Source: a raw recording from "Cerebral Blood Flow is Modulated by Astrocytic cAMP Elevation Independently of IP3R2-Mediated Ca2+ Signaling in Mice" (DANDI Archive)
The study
Astrocytes wrap the brain's blood vessels. The authors ask whether raising astrocyte cAMP changes vessel diameter, and whether this needs calcium release through the IP3 receptor type 2. In test mice, astrocytes express bPAC, a bacterial enzyme that makes cAMP under blue light.

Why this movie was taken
It is one of many recordings and belongs to the control group for the bPAC mice; whether a control virus was given is not stated. Male C57BL/6J mouse, about 10 weeks, ketamine-xylazine anaesthesia; somatosensory cortex from above, one-photon macroscope. Albumin-mScarlet labels blood plasma, so surface vessels are bright. Left: fluorescence. Right: smoothed change from the first 18 s (grey none, white brighter, black dimmer; -5% to +5%). Bright lines along both walls mean widening, dark lines narrowing; one of each means movement. Slow, even vessel brightening can come from background bleaching. A 25 ms blue-light pulse is expected at about 19 s, but its time is not stored in the file. The clip covers 0 to 119.2 s, 150 frames, 0.8 s apart, each averaging four raw frames (5 Hz). It is an excerpt; sideways shifts were corrected and broad brightness changes divided out. Scale not recorded.

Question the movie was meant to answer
In a control mouse, does vessel diameter or brightness change around or after the light pulse, and if so where and when?

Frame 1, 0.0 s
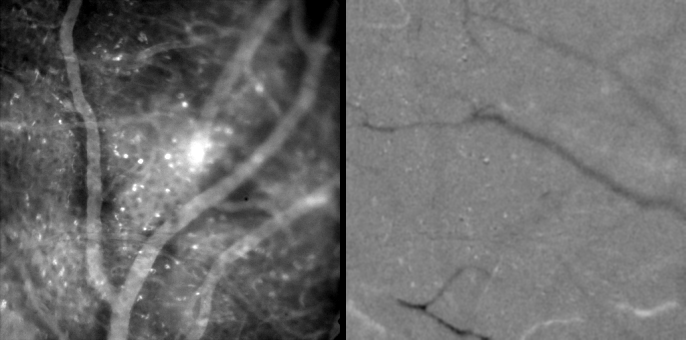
Blood crosses this patch of somatosensory cortex in pial arteries and veins. Smooth muscle in the arterial walls sets their diameter, while astrocyte endfeet ensheath the vessels within the cortex. The mScarlet-tagged albumin fills the plasma, so in one-photon imaging a vessel's brightness depends partly on the depth of its plasma column. In bPAC mice, blue light would raise astrocyte cAMP. This control tests what light, anaesthesia and spontaneous vessel activity do without that drive, assuming its astrocytes lack bPAC.

The pulse is still about 19 s away, yet the vascular bed is not at rest. The broad trunks, two of which converge into one, are probably veins, and they show no paired wall lines, so their calibre is close to its early average. A slender vessel crossing them, barely visible in fluorescence, is dimmer than its average along most of its length, and a fainter, blurrier one runs roughly parallel to it. Each is dark as a single filled band and not along two walls, so the blood inside probably holds less plasma and more red cells; narrowing is not shown, and the vessel type is not yet clear. A small branched vessel is also dark while a few short segments are bright, so the departures are local and not uniform. Any light response must stand out from this existing variation.

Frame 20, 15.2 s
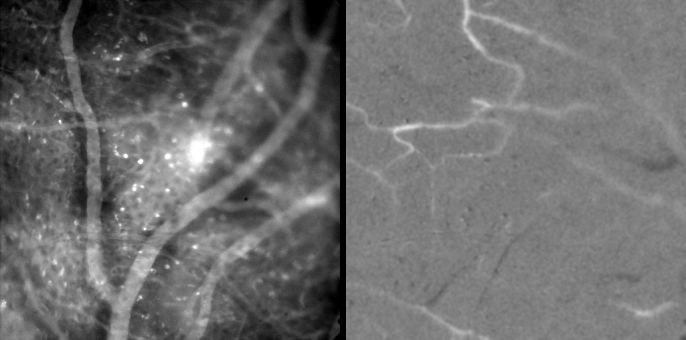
Before the expected pulse, the slender vessels are changing mainly in their contents, probably as stretches of blood richer in plasma or in red cells pass through. Whole segments brighten or dim as single filled bands, without paired wall lines, and reverse within one to three seconds: the long oblique vessel is dark at 0 s, bright at 4.8 s and dark again at 6.4 and 9.6 s. A plasma-rich stretch then crosses it, bright in the fine feeder at 9.6 s, in the near part at 10.4 s with an abrupt front, and in the far part at 11.2 s. Blood therefore appears to run from the thin feeder into the wider vessel toward the field edge, as in a venule. A connected branching network switches from bright to dark between 10.4 and 12.8 s, while an adjoining small loop goes the other way. By 15.2 s several of these branches are bright.

Such rapid reversals and sharp boundaries fit uneven plasma content better than smooth-muscle tone. These may be meningeal vessels above the cortex, but that is a guess. The broad trunks show no paired wall lines, so their calibre looks steady. Single walls do change: a short bright line on one trunk at about 12–15 s and a dark line on the converging one from 14.4 s. They fit slight displacement or unmixed streams, and arise before the light.

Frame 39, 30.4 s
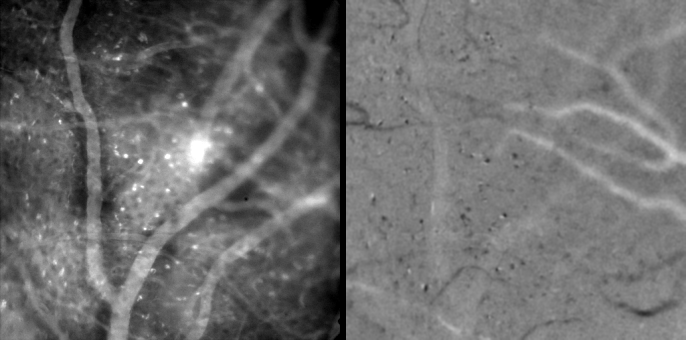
Around the expected pulse, the slender vessels keep exchanging plasma-rich and plasma-poor blood, and nothing here requires a light response. In the connected branches converging at one edge of the field, near average at 17.6 s, plasma-rich blood reaches the winding upstream part at 18.4 s, fills them by 20.0 s and has given way to a dark stretch by 21.6 s. Their upstream end fills at 15.2, 19.2, 24.0 and 28.8 s, every 4–5 s, so the surge near the pulse falls on a rhythm already running. Coincidence is likely, though one trial with an unrecorded pulse time cannot exclude a contribution from light. The branches change as filled bands, so a calibre change is not shown.

In the oblique vessel a bright stretch lies at the thin end at 22.4 s, reaches midway at 23.2 s and the field edge by 24.0 s, again drainage from thin to wide as in venules.

One broad trunk is faintly brighter across its width from about 20 s, continuing a slow rise, which suggests a plasma-signal or background change, not dilation. Along one stretch of it a thin dark line follows a single wall, faint before 18 s and clearest at 26–29 s. The opposite wall does not darken, so this fits slight displacement or an unmixed red-cell-rich stream better than narrowing.

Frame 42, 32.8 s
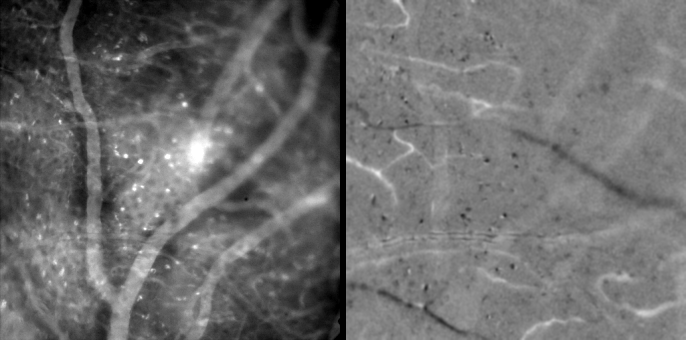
The slender vessels keep carrying successive stretches of plasma-rich and plasma-poor blood in the same direction. The connected branches lose their bright filling by 31.2 s. In the long oblique vessel the brightness fades first at the thin end and lingers toward the convergence. Meanwhile a dark stretch in the fine vessel at that thin end reaches farther along by 31.2 s, and by 32.8 s the oblique vessel is dark almost to the field edge. This order supports venule-like drainage toward the convergence, and the dark stretch probably has a higher haematocrit.

By 32.8 s, fine branches elsewhere brighten, including a loop that was dark at 30.4 s. Separate vessels switching within about a second suggests a shared pressure or flow fluctuation, but that is a guess.

The broad trunks stay slightly bright without paired wall lines; the one-wall dark line on one trunk is weakening. Fine alternating lines crossing one trunk suggest slight displacement. About 14 s after the expected pulse, no calibre response is evident.

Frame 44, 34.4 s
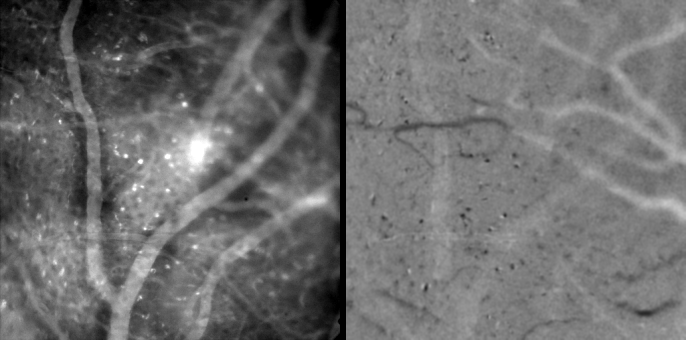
Flow in the slender vessels is again clear: blood runs from the thin branches toward the convergence. Plasma-rich blood fills fine branches just upstream of the dark oblique vessel at 32.8 s. By 33.6 s it has entered that vessel's near part while dark blood remains only at the far end, and by 34.4 s the bright filling has reached the field edge and its rear is fading. A darker stretch, probably richer in red cells, already follows in the fine feeding vessel. A winding neighbouring branch likewise fades upstream while its downstream continuation stays bright. Flow joining from smaller into wider vessels strengthens the venule reading.

Elsewhere, a curved branch goes from bright to dark and an upstream loop also darkens, so the turnover is not one uniform brightening.

The broad trunks keep their faint, even brightening without paired wall lines, so about 15 s after the expected pulse blood composition is changing, with no visible change in calibre. The displacement lines vanish by 33.6 s, which fits a brief movement.

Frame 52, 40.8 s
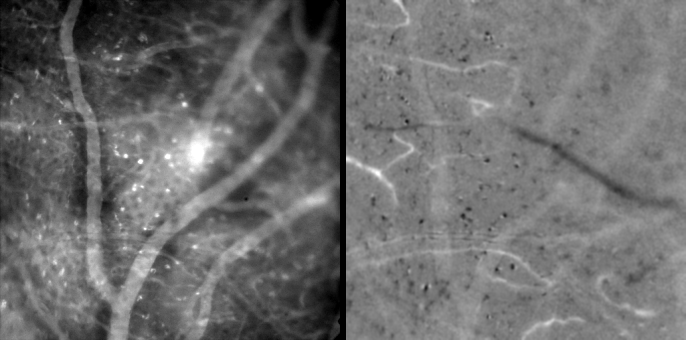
The oblique vessel goes through a full turnover of its blood, which strengthens the venule reading. Its plasma-rich filling drains from the thin end, survives only near the field edge at 35.2 s and is gone by 36.8 s. A dark stretch, probably rich in red cells, spans the fine feeding vessel at 40.0 s and just reaches the oblique vessel's thin end. By 40.8 s it fills that vessel while the feeder has largely cleared. The dark stretch already in the feeder at 34.4 s never appeared clearly downstream, perhaps because other inflow diluted it.

The winding neighbour repeats the pattern, brightening upstream at 36.8 s and nearer the convergence by 37.6 s, while the oblique vessel's feeder stays dark. The two networks had filled together at 33.6 s, so they probably share some of their timing but also receive different stretches of blood.

The broad trunks stay faintly bright without sustained paired wall lines. About 22 s after the expected pulse, no calibre response is evident.

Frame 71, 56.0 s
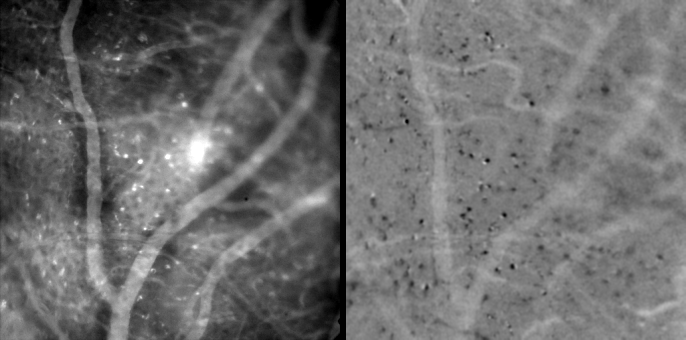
The slender vessels keep renewing their blood in uneven stretches, while the broad trunks slowly gain plasma signal without changing calibre. The oblique vessel's dark filling is washed out by plasma-rich blood that enters it and the parallel network together at 41.6 s. Three more dark stretches, probably rich in red cells, then cross it at 43.2–44.8, 45.6–48.0 and 49.6–51.2 s. Each darkens the feeder or thin end first, then the whole vessel, and finally only the part near the field edge, so blood still runs from feeder to edge. The feeder's dark blood is delivered downstream within about a second in these passages, and brighter blood follows each one.

From about 55 s the turnover is the weakest so far. By 56.0 s most slender vessels are closer to average, and the trunks stand out as faint, filled bright bands without paired wall lines. Such a slow, even rise fits background bleaching better than dilation. About 37 s after the expected pulse, no light-linked calibre change is evident.

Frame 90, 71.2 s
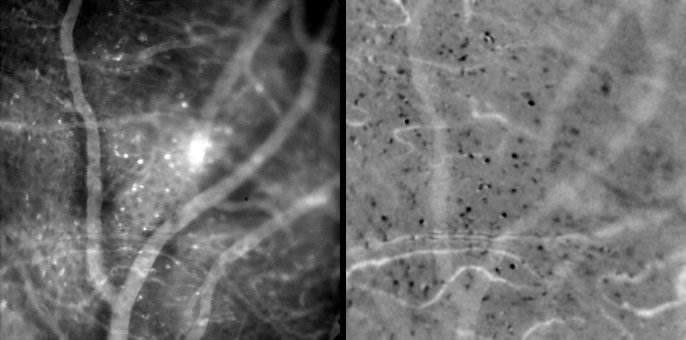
The slender vessels resume strong turnover of plasma-rich and plasma-poor blood, while the broad trunks hold their calibre. Plasma-rich blood fills most of the oblique vessel at 64.0 s, survives in its far half at 65.6 s and is gone by 66.4 s. At 68.0 s a second filling enters the oblique vessel and the parallel network together; by 68.8 s it has left the near parts and survives downstream, and by 71.2 s a dark stretch, probably rich in red cells, lies in the oblique vessel's far half. Draining from the thin end first again shows flow toward the edge.

Other networks keep different timing: near the trunk confluence, a winding vessel and an arching neighbour are bright at 71.2 s. Both the oblique and winding vessels stay bright and continuous where they cross the trunks. They therefore probably lie above them, which favours my meningeal guess over cortical venules.

The trunks remain faintly, evenly bright without paired wall lines. Alternating fine lines across one trunk suggest slight displacement again. About 52 s after the expected pulse, no light-linked calibre change is evident.

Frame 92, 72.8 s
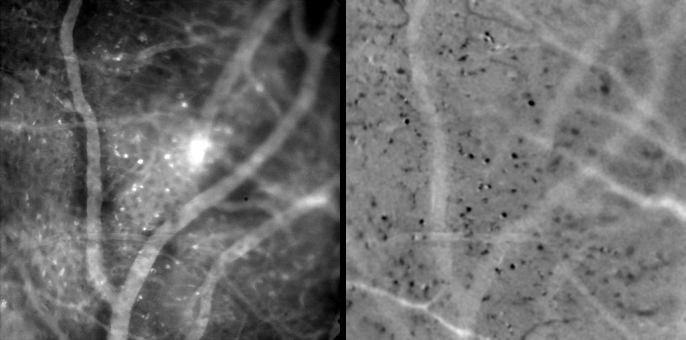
Plasma-rich blood sweeps through the oblique vessel, giving another clear view of its flow direction. At 71.2 s the bright stretch sits in the thin feeder while the far half is still dark. By 72.0 s it extends through most of the vessel, ending abruptly short of the field edge, and by 72.8 s its front has reached the edge while the thin end fades. The order, feeder first and edge last, is the same as in earlier passages.

A separate, roughly parallel network does the same: its winding upstream segment and long branches are bright at 72.0 s, but by 72.8 s the winding part has darkened and the filling survives mainly downstream. Near the trunk confluence, the arching vessel clears and the winding one empties along its curve, while a branch joining it fills, probably from another inflow.

These filled bands show changing blood content, not dilation. The trunks stay evenly, faintly bright without paired wall lines, so no light-linked calibre change is evident about 54 s after the expected pulse.

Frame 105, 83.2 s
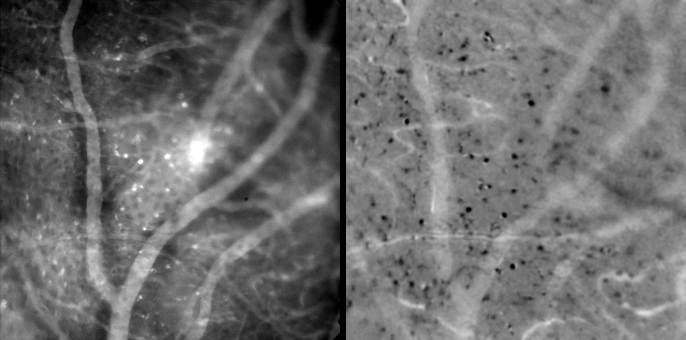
Plasma-rich and plasma-poor blood keeps turning over in the slender vessels, and both kinds of stretch support the feeder-to-edge flow direction. The feeder's bright filling at 76.0 s crosses most of the oblique vessel by 76.8 s and survives only in its far half at 77.6 s. At 81.6 s a dark stretch, probably rich in red cells, fills the fine vessel crossing one trunk toward the feeder. By 83.2 s that vessel has cleared and the oblique vessel's far half is dark, probably the same blood downstream, though the sampling cannot prove it. Bright fillings in the feeder at 74.4, 78.4 and 80.0 s appear only weakly downstream, which suggests dilution by other inflow.

The parallel network fills strongly at 76.0 s, clears by 78.4 s and partly refills at 80.0 s, while the vessels near the confluence empty and refill on their own timing.

The trunks stay evenly bright. A short bright line lies along only one wall of one trunk, strongest around 80–82 s. It could be an unmixed plasma-rich stream or slight displacement; without a partner it does not show widening. About 64 s after the expected pulse, no light-linked calibre change is evident.

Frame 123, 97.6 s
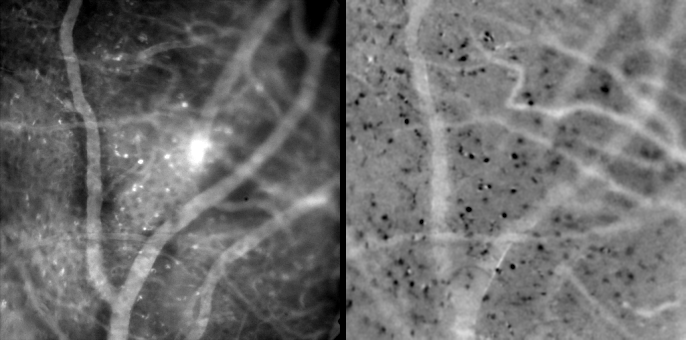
Two neighbouring networks of slender vessels, the oblique vessel's and the parallel one, gain and lose plasma-rich blood nearly together. Their upstream parts fill at 86.4 s while the oblique vessel is still dark, both networks are bright at 87.2 s, and only their downstream parts remain bright at 88.0 s. At 92.8 s the parallel network and the oblique vessel's feeder fill strongly, by 93.6 s the filling lies in the far parts of both, and both have largely cleared by 95.2 s. At 97.6 s both networks are bright again. Each passage runs upstream to downstream in about 1–2 s, and the strong ones return every 4–6 s, so the two probably share an upstream source or a flow fluctuation, while vessels near the confluence keep different timing.

The trunks keep their slow, even brightening. A thin bright line follows one wall of a confluent trunk, faint earlier and clearest at 95–98 s. It is probably an unmixed plasma-rich stream from a tributary, or slight displacement, since no matching opposite line indicates widening. About 79 s after the expected pulse, no light-linked calibre change is evident.

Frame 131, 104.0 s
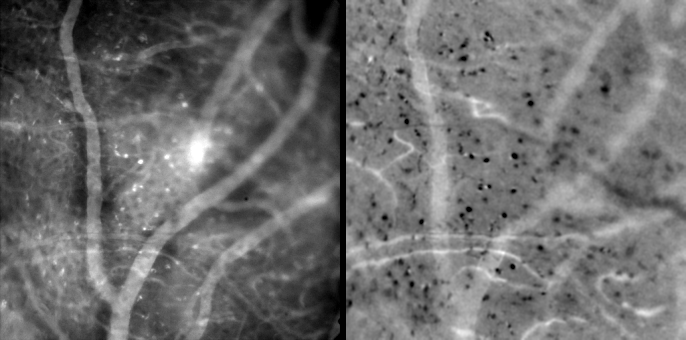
Plasma-rich blood crosses the oblique vessel's network and the parallel one almost together, which strengthens the view that they share an upstream source or flow fluctuation. The previous filling drains from upstream and is nearly gone by 100.0 s. At 100.8 s new bright stretches occupy both networks' feeders, by 101.6 s they reach far downstream, and by 103.2 s both networks have cleared. By 104.0 s a dark stretch, probably rich in red cells, lies in the oblique vessel's far half while a small upstream loop is already bright, again fitting feeder-to-edge flow.

Two slender vessels crossing the trunks above the confluence are also bright at 104.0 s. They diverge and continue separately, so they are probably neighbouring vessels and not the widening walls of one.

The one-wall line on the confluent trunk fades at 98.4 s and returns faintly at 100.8–101.6 s, still without a partner, so it comes and goes as a passing plasma stream or displacement would. The trunks stay evenly bright without paired wall lines. About 85 s after the expected pulse, no light-linked calibre change is evident.

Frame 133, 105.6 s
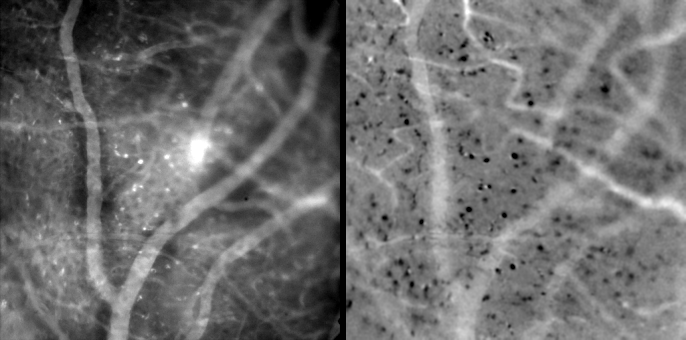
Plasma-rich blood replaces the dark stretch in the oblique vessel within about 1.6 s, one of the clearest single passages so far. At 104.0 s the bright filling sits in the small upstream loop. By 104.8 s it has moved along the feeder and begun to enter the oblique vessel, where the dark stretch is fading. By 105.6 s the loop has largely cleared and the filling reaches the field edge, bright enough to see in the raw fluorescence. This order again supports feeder-to-edge flow.

The parallel network fills by 105.6 s, strongest in its winding upstream part, and a bent vessel near the far edge brightens too. This fits a shared source or flow fluctuation, with the parallel network perhaps slightly later. Meanwhile the vessels above the confluence lose most of their filling, so their timing remains separate.

The slender vessels brighten as filled bands, and the trunks show no paired wall lines. About 87 s after the expected pulse, blood content is changing, with no evident light-linked calibre change.

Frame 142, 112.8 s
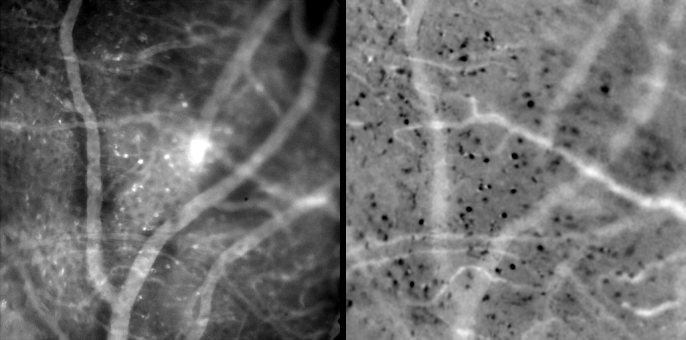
The two networks fill together but then separate, so a shared source or flow fluctuation cannot explain all of their timing. The previous plasma-rich filling drains from upstream, surviving mainly downstream at 107.2 s and gone from both by 108.0 s. By 110.4 s both have refilled, with the oblique vessel's bright front ending short of the field edge. That front has reached the edge by 111.2 s, but by 112.0 s a dark stretch, probably rich in red cells, has replaced the filling in one branch of the parallel network. By 112.8 s this darkness has faded there and appears farther downstream beyond a trunk, while the oblique vessel stays bright, the longest filling it has held so far. Local branching and mixed inflow probably set how long each filling lasts.

A dark stretch in the oblique vessel's feeder at 107–108 s leaves no clear trace downstream. Near the confluence, the arching vessel fills by 112.8 s on its own schedule.

The trunks stay evenly bright without paired wall lines: about 94 s after the expected pulse, no light-linked calibre change is evident.

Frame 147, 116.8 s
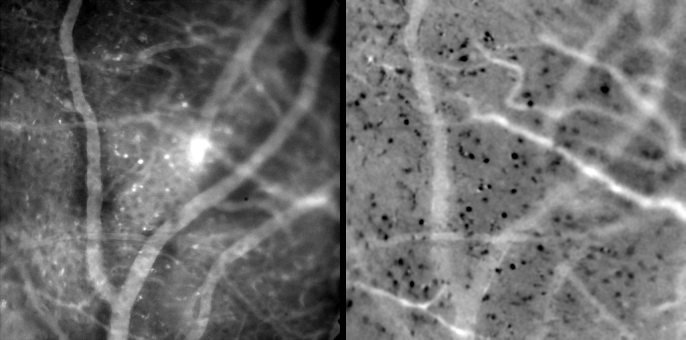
Two successive plasma-rich fillings nearly merge in the oblique vessel, because the second arrives before the first has drained. The feeder clears by 113.6 s and the thin end dims by 114.4 s while the downstream part stays bright. New plasma-rich blood enters the upstream branches at 115.2 s, fills the feeder and loop strongly at 116.0 s, and by 116.8 s has left them and brightened the oblique vessel to the field edge.

The parallel network takes up its own filling at nearly the same time: its upstream and winding parts are bright at 116.0 s, and by 116.8 s the filling extends across the trunks as the upstream end clears. This again suggests a shared source or flow fluctuation.

Near the confluence, the arching vessel brightens at 112.8 and 116.0 s, each time followed by its near foot and the vessel it meets, probably its outflow.

A one-wall line on the confluent trunk comes and goes without a partner. About 98 s after the expected pulse, no light-linked calibre change is evident.

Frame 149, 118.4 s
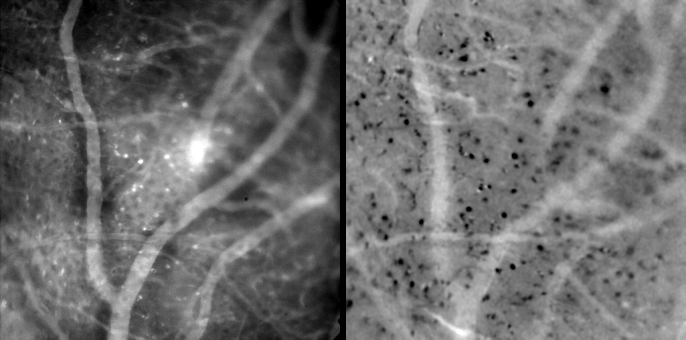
The slender vessels wash out their plasma-rich filling faster than they are resupplied, so both networks return close to their early average. By 117.6 s the oblique vessel has lost nearly all of it, apart from a remnant near the field edge. In the parallel network the winding upstream part fades first while its downstream branch stays bright, and by 118.4 s that branch has faded too. This order again supports flow toward the edge. The small upstream loop brightens at 118.4 s, probably the start of another filling.

The vessel meeting the trunk near the confluence clears from its far end, keeping only a short bright stretch beside or over the trunk. It may drain into the trunk, but overlap at another depth is possible.

With the slender vessels cleared, the trunks stand out as evenly bright bands without paired wall lines, which fits background bleaching better than dilation. Almost 100 s after the expected pulse, this trial shows continuing changes in blood content but no evident light-linked calibre change.

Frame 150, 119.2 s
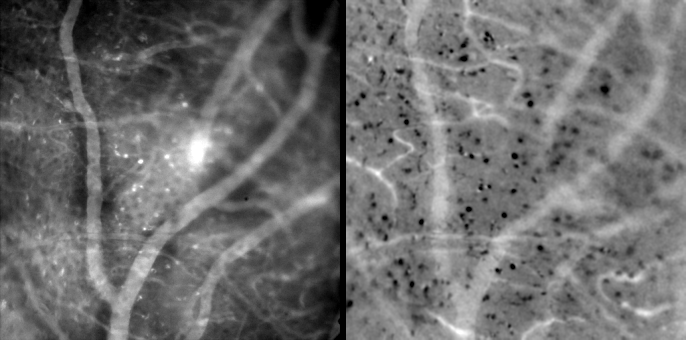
The slender vessels take up plasma-rich blood again within 0.8 s, so the quiet state at 118.4 s was only a trough between two fillings. A branched vessel beside one trunk, faint at 118.4 s but filled many times earlier in the recording, is bright through its fork and winding arm. Small branches beyond that trunk, a separate fine looped vessel near the far edge and a short branch near the confluence brighten as well. Such widespread timing favours a shared pressure or flow fluctuation, though chance overlap is possible, and one interval cannot show flow direction. A tiny branch now stands out across the trunk, again suggesting that some of these vessels lie above it.

The fillings are single bands, so they show blood content, not dilation. Fine alternating lines where vessels cross one trunk suggest slight displacement.

The trunks remain evenly bright without paired wall lines. By the clip's end, about 100 s after the expected pulse, this control trial shows recurrent plasma-signal changes that began before it, and no evident light-linked calibre change.

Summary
Plasma albumin reports how much plasma lies in each vessel, so its signal shifts with blood composition as well as calibre. The slender vessels carry uneven blood: plasma-rich and probably red-cell-rich stretches fill and clear whole segments within seconds. This began before the expected pulse (about 19 s), with the oblique vessel dark at 0 s and bright by 4.8 s, and continued to 119.2 s. Strong fillings often recurred every 4–5 s. Blood ran from thin feeders into wider branches toward the field edge, as in venules: the feeder led the oblique vessel by about 0.8 s throughout, clearly at 9.6–11.2, 45.6–48.0, 71.2–72.8 and 104.0–105.6 s. The oblique and parallel networks often filled together (41.6, 68.0, 87.2, 101.6 s) but separated at 112 s. Turnover was weakest at 55–58 s; the oblique vessel's longest filling lasted from 110.4 to 116.8 s.

The broad trunks, probably veins, brightened slowly, by about 0.5–2.5% at the end. The rise shows no step at the pulse and fits circulating albumin being renewed while static background bleaches.

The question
This movie answers partly. No light-linked calibre change is evident in the broad trunks: none shows sustained paired wall lines, and measured widths stay within about 1% of their early value in the 13 s after the expected pulse. Later drifts are slow and mostly within 2%; one stretch reaches about 3% near 80 s, where crossing vessels and bleaching background blur its edges. Single walls do change: dark lines at 14–16 s and, from before the pulse, at about 16–36 s; bright lines near 12–15, 80–82 and 95–98 s. None has a partner, so they fit slight displacement or unmixed streams. Brightness does change: the trunks rise slowly and the slender vessels fluctuate throughout. The surge at 19–20 s was already visible upstream at 18.4 s and falls on a rhythm of fillings at 15.2, 19.2, 24.0 and 28.8 s, so a light effect is unlikely.

The limits are one trial, an unrecorded pulse time, no securely identified arteriole, and slender vessels whose changing contents could hide small calibre changes. Alone, this control says nothing about cAMP or IP3 receptors.

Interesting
1. The slender vessels cross the trunks unbroken and carry unevenly mixed blood (71.2, 105.6 s). They may be meningeal: dural vessels lie above the brain surface (PMC11931294). I am confident of changing contents and flow direction, moderately of position. Depth-resolved two-photon imaging with labelled red cells would test both.

2. Two networks often fill together, at intervals of 4–5 s, while vessels near the confluence follow other timing. A shared feeder or a pressure fluctuation could cause this; the coupling is moderate and its cause is a guess. At 0.8 s sampling, a faster rhythm such as breathing could also appear slow. Faster imaging with breathing and blood-pressure recordings could separate them.

3. Many bright puncta between the vessels dim steadily, by about 4% at the end. The dimming is already under way before the pulse, so light did not start it. They probably hold static fluorophore that bleaches without renewal, perhaps albumin taken up by macrophages, or autofluorescent material. Dimming is clear; identity is a guess. Macrophage labelling, mice without the tracer, and recovery after darkness would test this.

